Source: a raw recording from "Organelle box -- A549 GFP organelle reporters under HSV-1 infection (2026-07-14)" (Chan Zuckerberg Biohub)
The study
Live A549 human lung adenocarcinoma cells, each well carrying one GFP-tagged organelle marker, are left uninfected or infected with mCherry-tagged herpes simplex virus 1 (HSV-1) at MOI 3 and imaged on a spinning-disk confocal every 3 h.

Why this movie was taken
It is one uninfected control field among 17 control and 32 infected fields with this marker, collected for comparison; nobody chose it for what it shows. Top left: GFP-tagged ATP1B3, a plasma membrane marker, as a maximum projection that may not span the cells' whole depth. Top right: label-free phase, reconstructed from brightfield, one plane. Bottom left: the virus's mCherry channel, one plane; no virus was added to this well. Bottom right: Hoechst (DNA), one plane. Seven frames, at 0, 3, 6, 9, 12, 15 and 18 h after virus was added to the infected wells; 0.351 µm per pixel. Fluorescence is shown at gamma 0.7 with fixed contrast, and the brightest parts can saturate. Bleaching, drift and focus are uncorrected. Cells can move, divide or detach unseen between frames, and fields of one well may overlap.

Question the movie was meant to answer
Without virus, how do the ATP1B3 signal, cell shape, cell number and nuclei look over 18 h, and does anything change?

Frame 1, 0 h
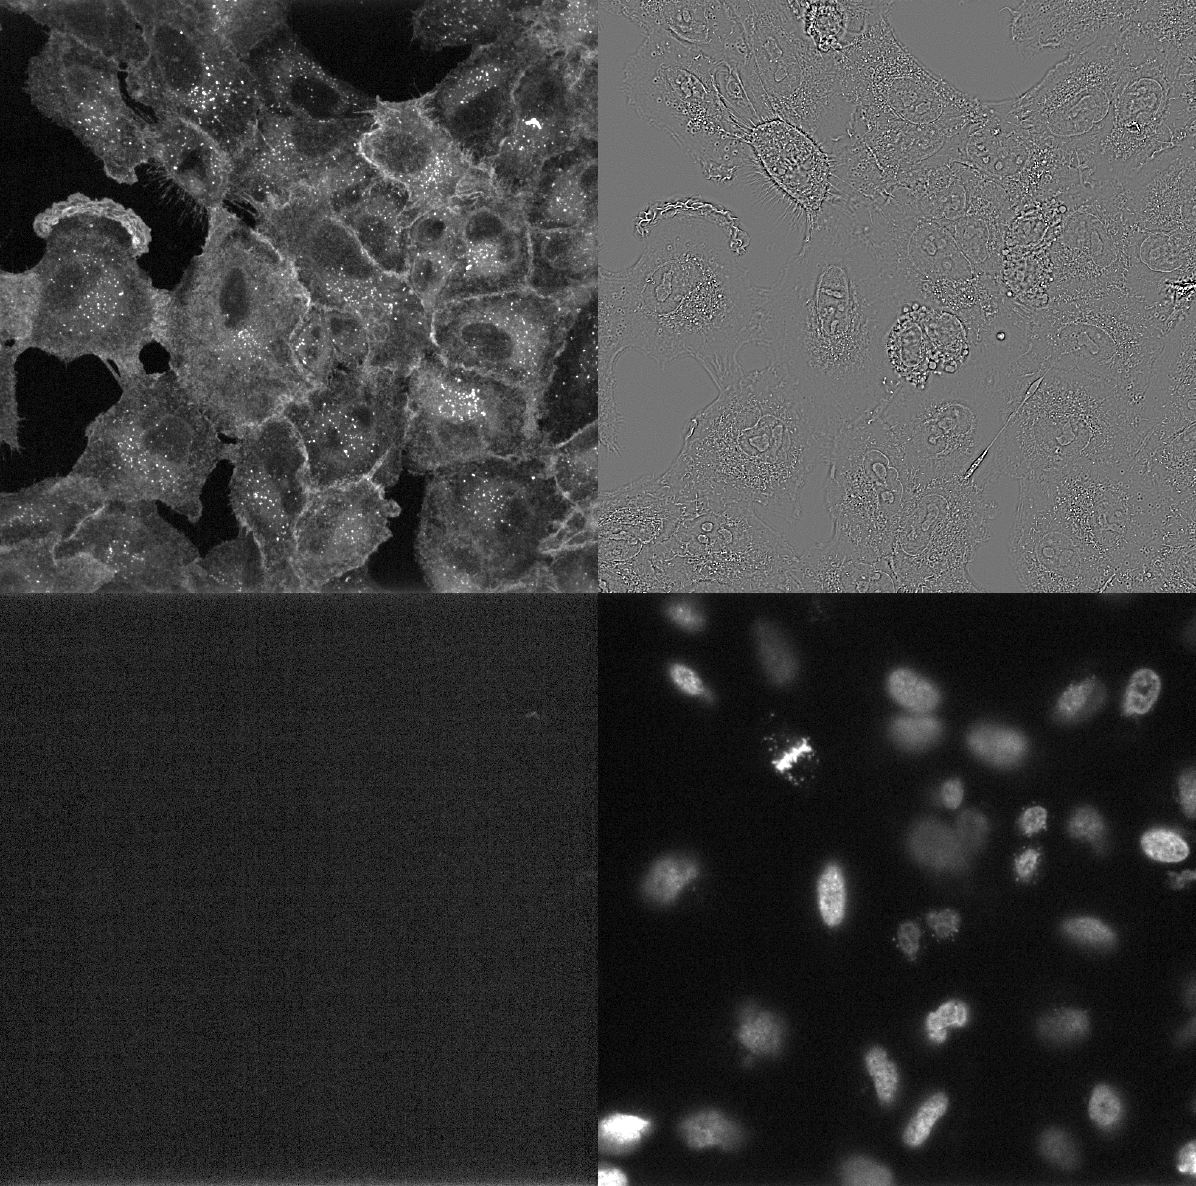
These A549 cells form a patchy epithelial sheet, and each carries GFP on ATP1B3, the β3 subunit of the Na⁺/K⁺-ATPase. In other work, β subunits help the catalytic α subunit fold and reach the surface, where the pump exports three Na⁺ for two K⁺ [PMC8192048], sustaining ion gradients and cell volume. This virus-free well tests how much the marker, cell shape, number and nuclei change through ordinary growth, handling and imaging.

The sheet starts out alive, motile and proliferating, with about 10% of the field still bare. ATP1B3 outlines cell contacts, where two membranes meet, and covers the broad cell surfaces; its abundant intracellular puncta, densest in one cell at lower right, are probably endosomes, lysosomes or secretory carriers. At a free edge, one cell has thrown up a crescent-shaped ruffle, its folded membrane concentrating the marker. Another cell is in mitosis: its chromosomes form a compact plate, and retraction fibres tether it to the substrate. DNA specks around the plate could be unaligned chromosomes, but similar specks flank small interphase nuclei, so they may be cytoplasmic. Two pairs of small nuclei sit in compact, blebby bodies; in phase a membrane already runs between the nuclei of each pair, so these are probably recent daughters, though early death could look similar. Most other nuclei are intact and oval, one near the bottom is strongly lobed, and blurred ones lie outside the Hoechst plane. The mCherry channel is essentially empty; its one faint speck coincides with a bright GFP clump that is also dense in phase, suggesting autofluorescent debris or bleed-through rather than virus.

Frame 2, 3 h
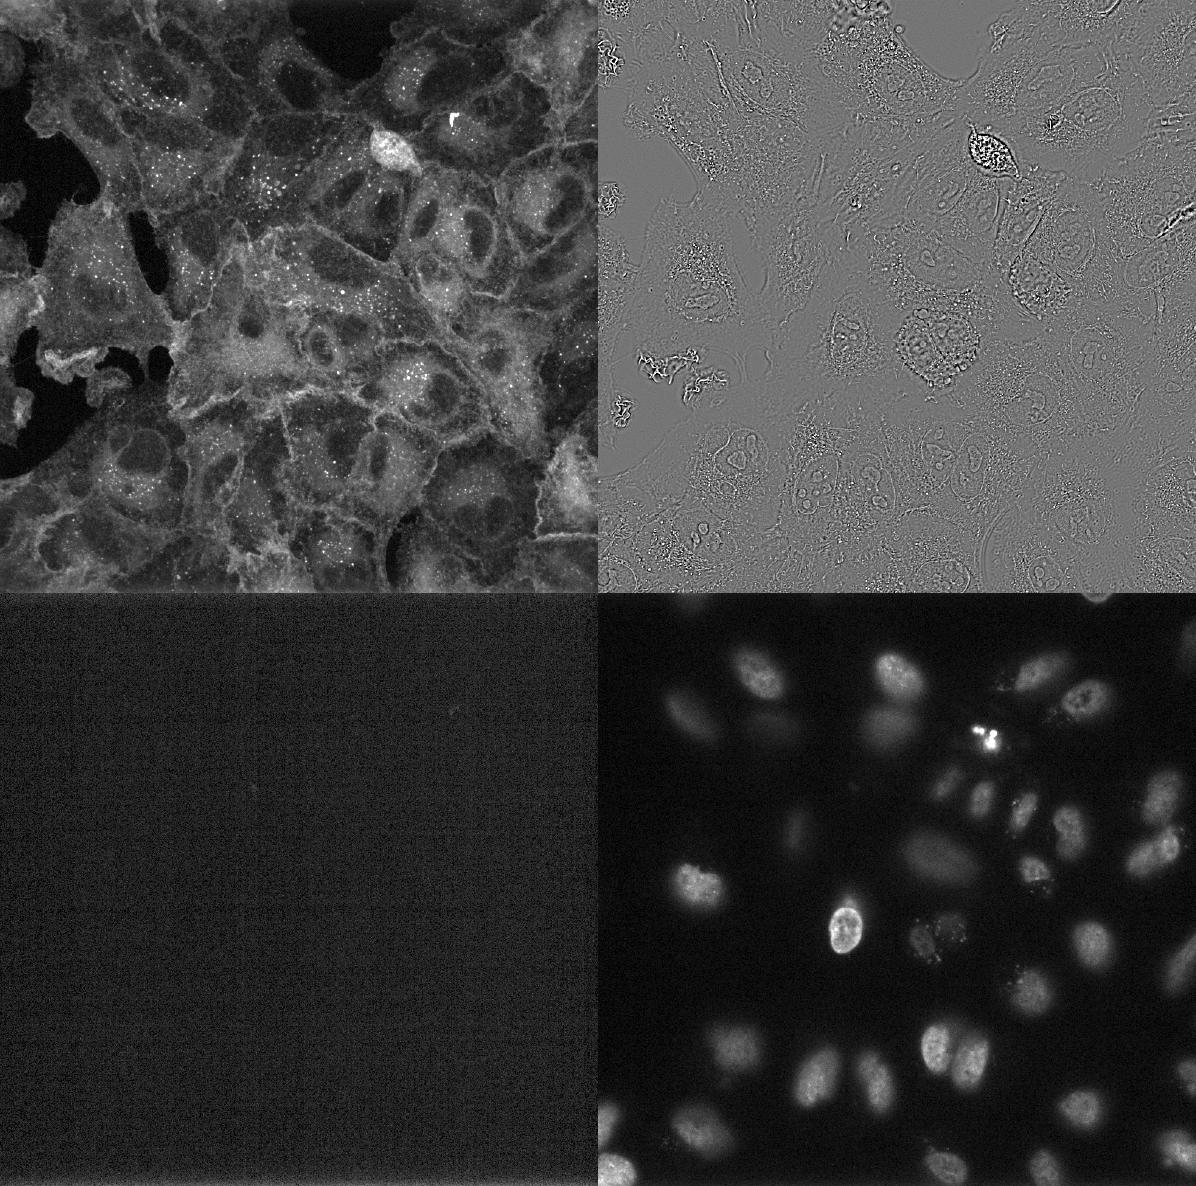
The sheet is spreading and turning over even without virus. Cells along the left and lower gaps have extended and flattened, halving the bare area from about 10% to 5% of the field, while ATP1B3 still marks contacts and puncta, although bright puncta are only about half as dense as at 0 h. The ruffling cell has lost its crescent and now carries folded membrane at its opposite edge, so its protrusive activity, probably Rac-driven actin assembly, has been redirected.

One cell near the top has probably undergone apoptosis: a shrunken body about 18 µm across with concentrated ATP1B3 and clumped, intense Hoechst sits where a large oval nucleus was. The metaphase plate is gone, so that cell probably left mitosis, though its daughters cannot be identified with confidence. Near the bottom, two adjacent oval nuclei with an ATP1B3-lined contact between them lie where one strongly lobed nucleus was, a possible second division that passed unseen.

Of the two small-nucleus pairs, one has moved apart and one of its cells has smoothed, supporting recent daughters; the other stays compact and blebby, but a membrane still runs between its nuclei, so it is probably two joined cells that have not yet respread. Hoechst specks flank interphase nuclei as they did at 0 h, so those around the plate may have been cytoplasmic rather than chromosomes. The faint mCherry speck moved with its GFP clump, and a second faint speck coincides with a small phase-dense, Hoechst-positive fragment, both arguing for debris rather than virus.

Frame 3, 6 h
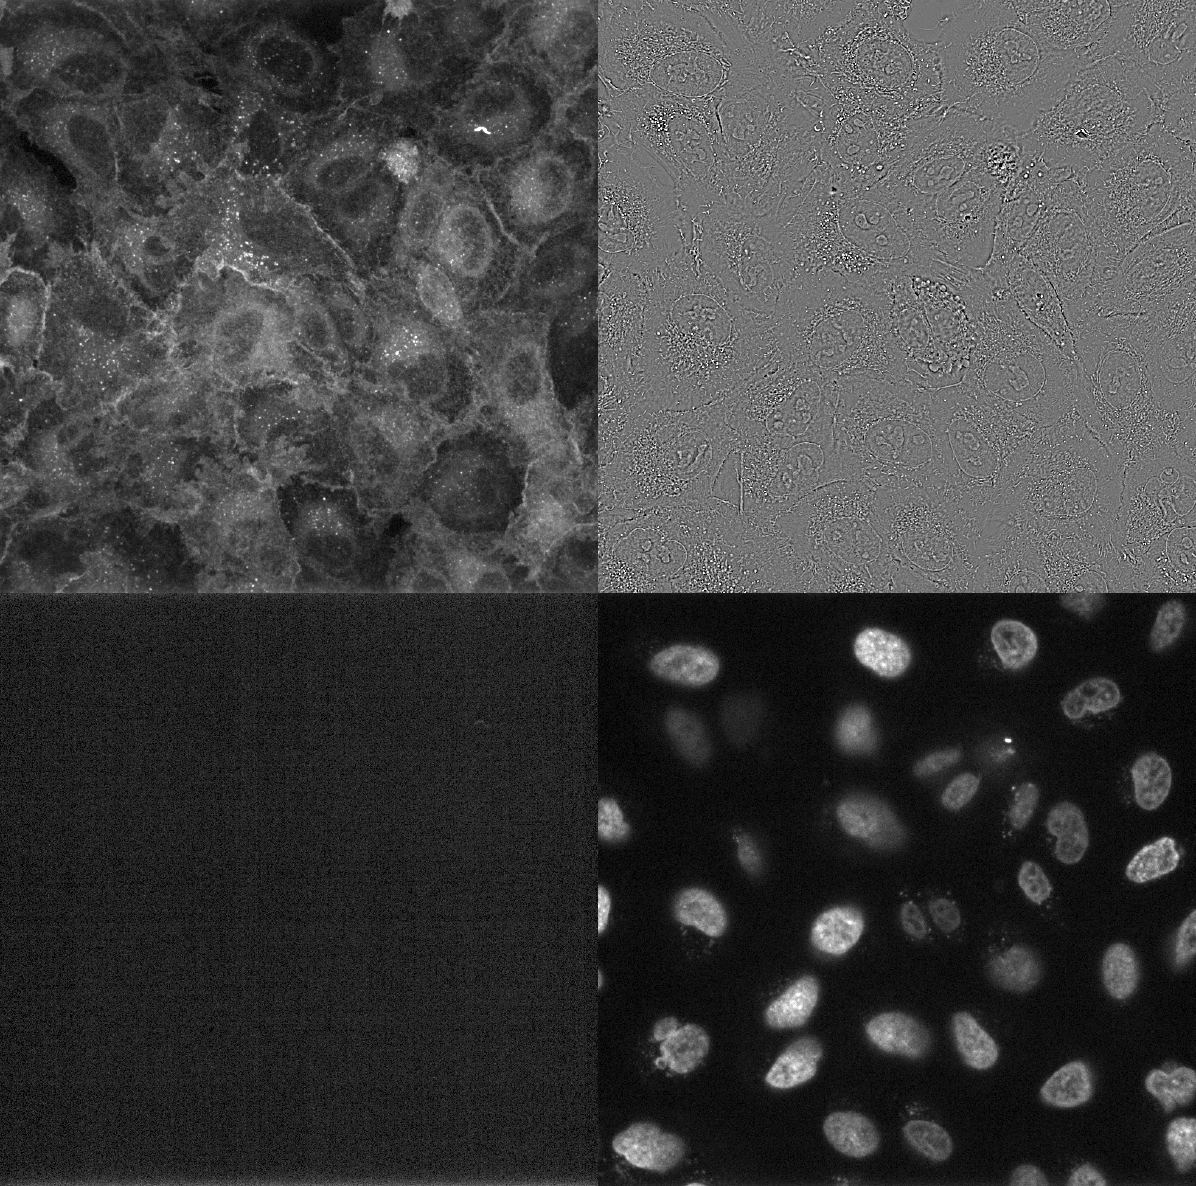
The sheet has almost sealed its gaps, mainly by cells spreading and crawling: under 1% of the field is still bare, flattened, ATP1B3-bearing cells cover the former space on the left, and the heavily folded margins there have disappeared. Lower-left contacts are less crisp, with ragged marker-rich edges, probably overlapping lamellae. Across the field the marker's sharp features have faded: bright puncta are little more than a quarter as dense as at 0 h and contact lines stand out less from cell surfaces. Three other uninfected fields lose bright puncta over the same 6 h, so this is a shared early change. It could reflect flattening, recovery from handling, bleaching or a changed focal plane, and the frames cannot say which.

The probable apoptotic cell remains as an ATP1B3-rich body, now about 15 µm across, but its Hoechst clumps have dwindled to a small bright speck and faint remnants, consistent with DNA breakdown or dispersal, although clumps may have left the plane.

The compact, blebby body with two small nuclei has begun to elongate; its nuclei are intact and a membrane lies between them. That weakens early death and favours two joined daughters slow to respread. Other nuclei look sharper, largely a focus effect; one at lower left is lobed with small satellites, suggesting nuclear abnormality without virus. I see no clear mitosis, and the mCherry speck still follows its GFP clump.

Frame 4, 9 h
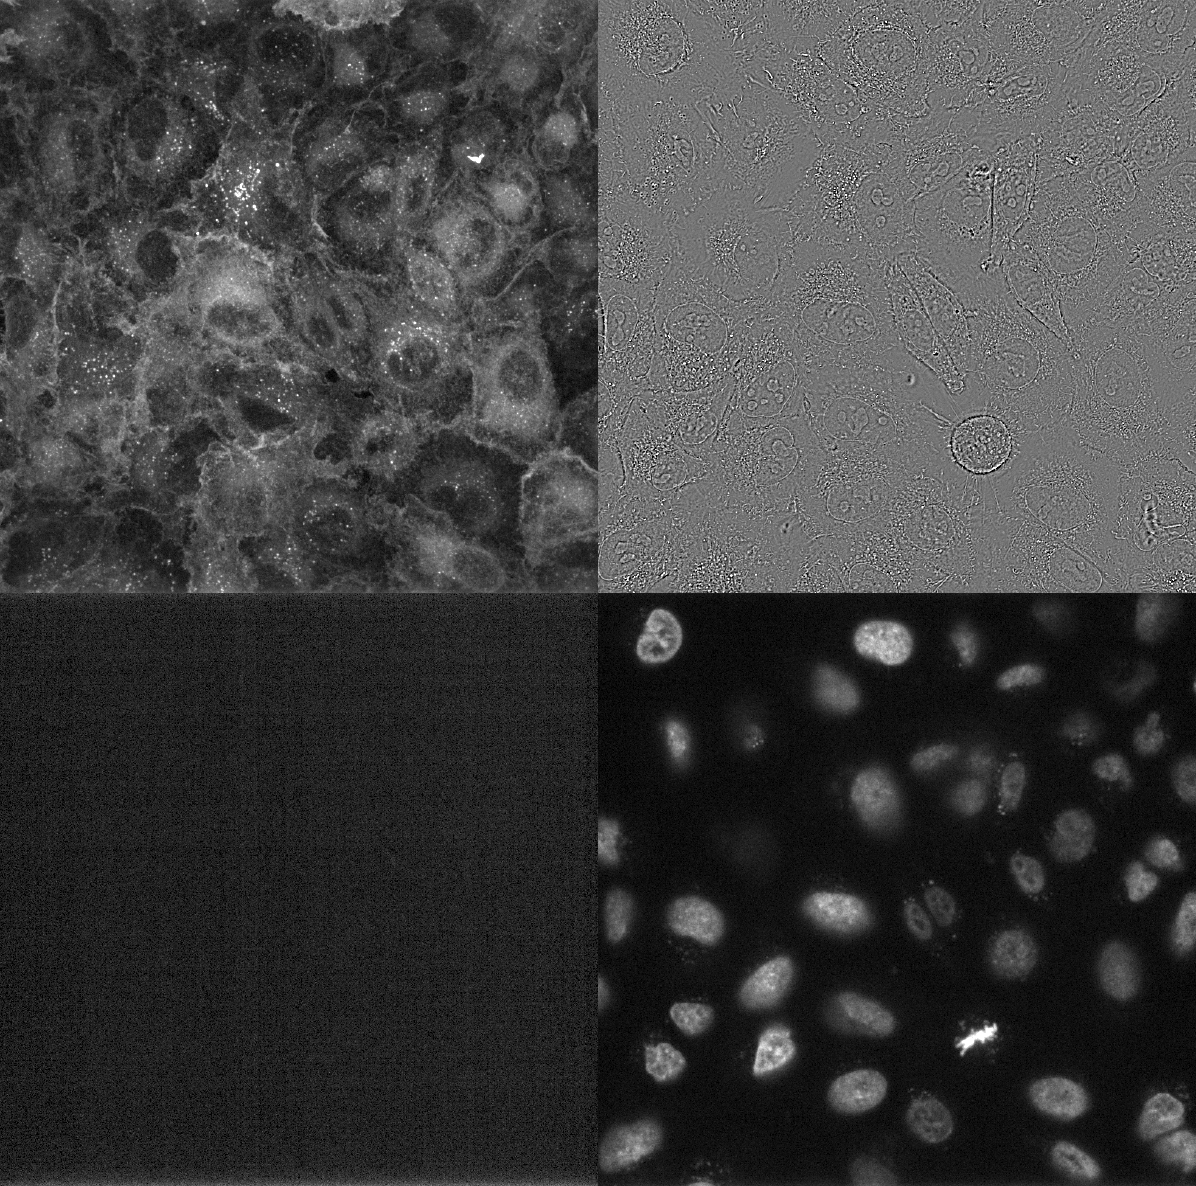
The sheet keeps proliferating without virus. In the lower right, a cell with an oval interphase nucleus at 6 h has rounded up within 3 h, leaving retraction fibres on the substrate. Its condensed chromosomes now form a ragged plate, consistent with prometaphase or metaphase; nearby specks could be unaligned chromosomes or cytoplasmic Hoechst. Near the right edge, two small nuclei replace one with coarse, bright chromatin, so that cell was probably in prophase and divided unseen. At lower left, two compact nuclei lie where the lobed one was, probably another division, although migration could explain it. In a large cell at upper right, the nucleus has rounded and its phase texture turned coarse with no clear nucleoli, suggesting prophase.

The apoptotic body has shrunk further but is not gone: a granular remnant about 11 µm across, still richer in ATP1B3 than its surroundings, persists, while its bright Hoechst speck has disappeared. That fits gradual breakdown, perhaps inside a neighbour that engulfed it. The joined pair has lost its blebs and become two slender cells lying side by side with intact nuclei, again arguing against death. ATP1B3 still marks contacts and surfaces; one central cell has brightened by about half, and puncta cluster more brightly in a few cells, perhaps as endosomes or lysosomes gather near the nucleus. The mCherry speck is no longer evident although its GFP clump persists.

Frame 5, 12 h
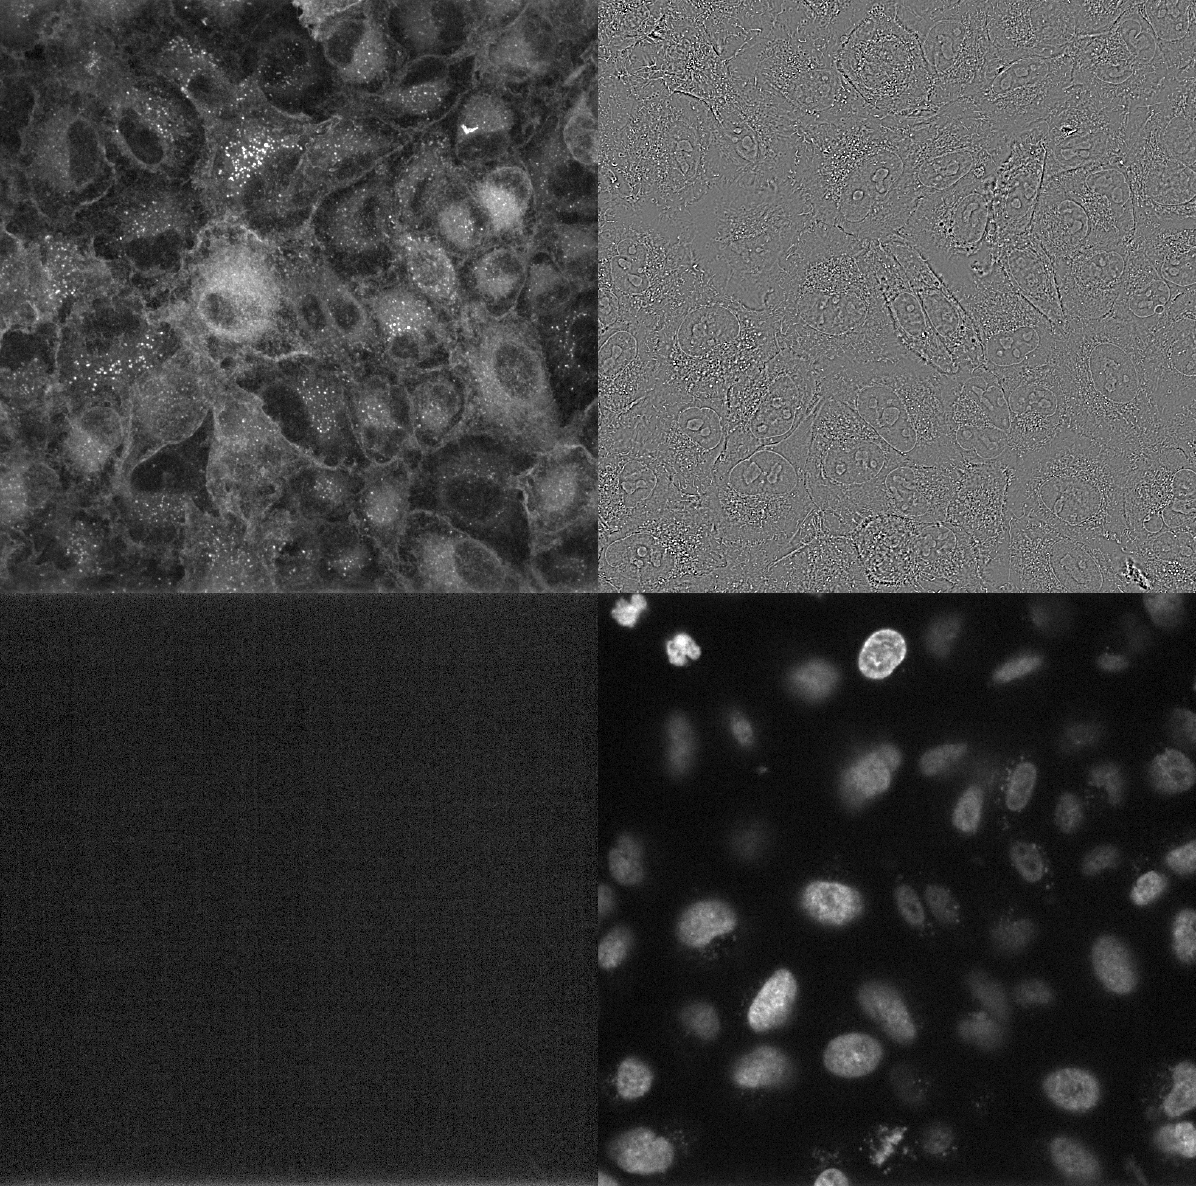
The sheet is in a productive run of division without virus. At upper left, one nucleus with coarse, bright chromatin at 9 h has been replaced by two compact, lobed, intense ones, probably daughters in telophase or early G1 whose chromatin has yet to decondense. At upper right, the large rounded nucleus with coarse phase texture has given way to two smaller nuclei in two compact cells, probably another division. The rounded mitotic cell at lower right has flattened; several dim interphase nuclei now lie there, so it probably divided and its daughters respread, though I cannot pair them securely. Near the bottom, a rounded cell has a ragged, speckled DNA cluster, probably prometaphase or metaphase. Near the top, a nucleus has gained a bright rim and coarse chromatin, suggesting prophase.

The apoptotic remnant can no longer be made out, so it has been cleared or shed within the last 3 h. The joined pair is now plainly two adjoining spindle-shaped cells, each with one nucleus, fitting daughters still in contact. The lower-left pair has moved apart, fitting a division.

ATP1B3 still marks contacts and surfaces. The central bright cell holds its level, a compact cell at upper right brightens by about a third, and puncta cluster tightly beside one nucleus, in the same zone as phase-dense granules, so they probably sit among a vesicle-rich cytoplasm. Elsewhere the marker's pattern is little changed from 9 h. The mCherry channel remains empty.

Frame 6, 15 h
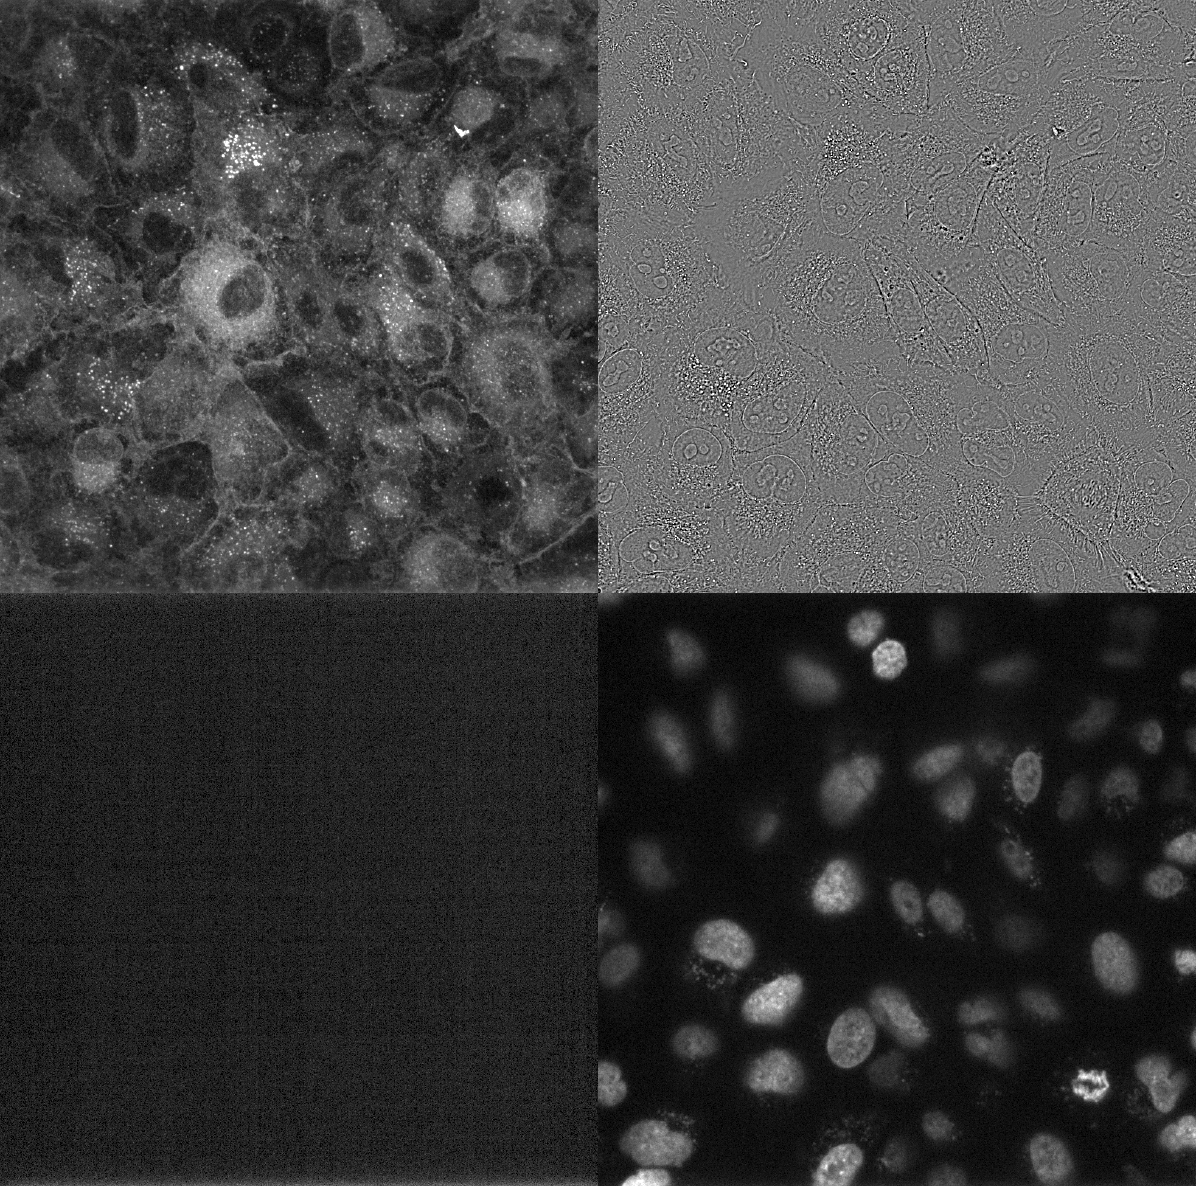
The sheet is still cycling without virus, and one earlier reading is now supported: two compact, bright nuclei lie side by side where the coarse-chromatin nucleus sat near the top, so that cell was in prophase and has since divided. At upper left, one probable daughter now has a smoother, dimmer oval nucleus, fitting decondensation into G1; its sister has probably left the field. At lower right, an oval interphase nucleus has become a ragged ring of condensed chromosomes, typical of prometaphase, when chromosomes gather around the forming spindle. Its cell margin is spiky, perhaps as it begins to retract. The condensed cluster near the bottom is gone, probably through mitotic exit, but I cannot identify its daughters securely.

The two spindle-shaped cells remain joined, each with an intact nucleus. At upper right, a compact cell, probably one of the daughters first seen at 12 h, brightens in ATP1B3 by about a third and now matches its neighbour, which was already bright. Puncta stay tightly clustered in one upper cell while the signal of its body rises, perhaps as endosomes or lysosomes gather. Contacts elsewhere keep the marker, so the changes of these 3 h are cell-specific. The mCherry channel remains empty.

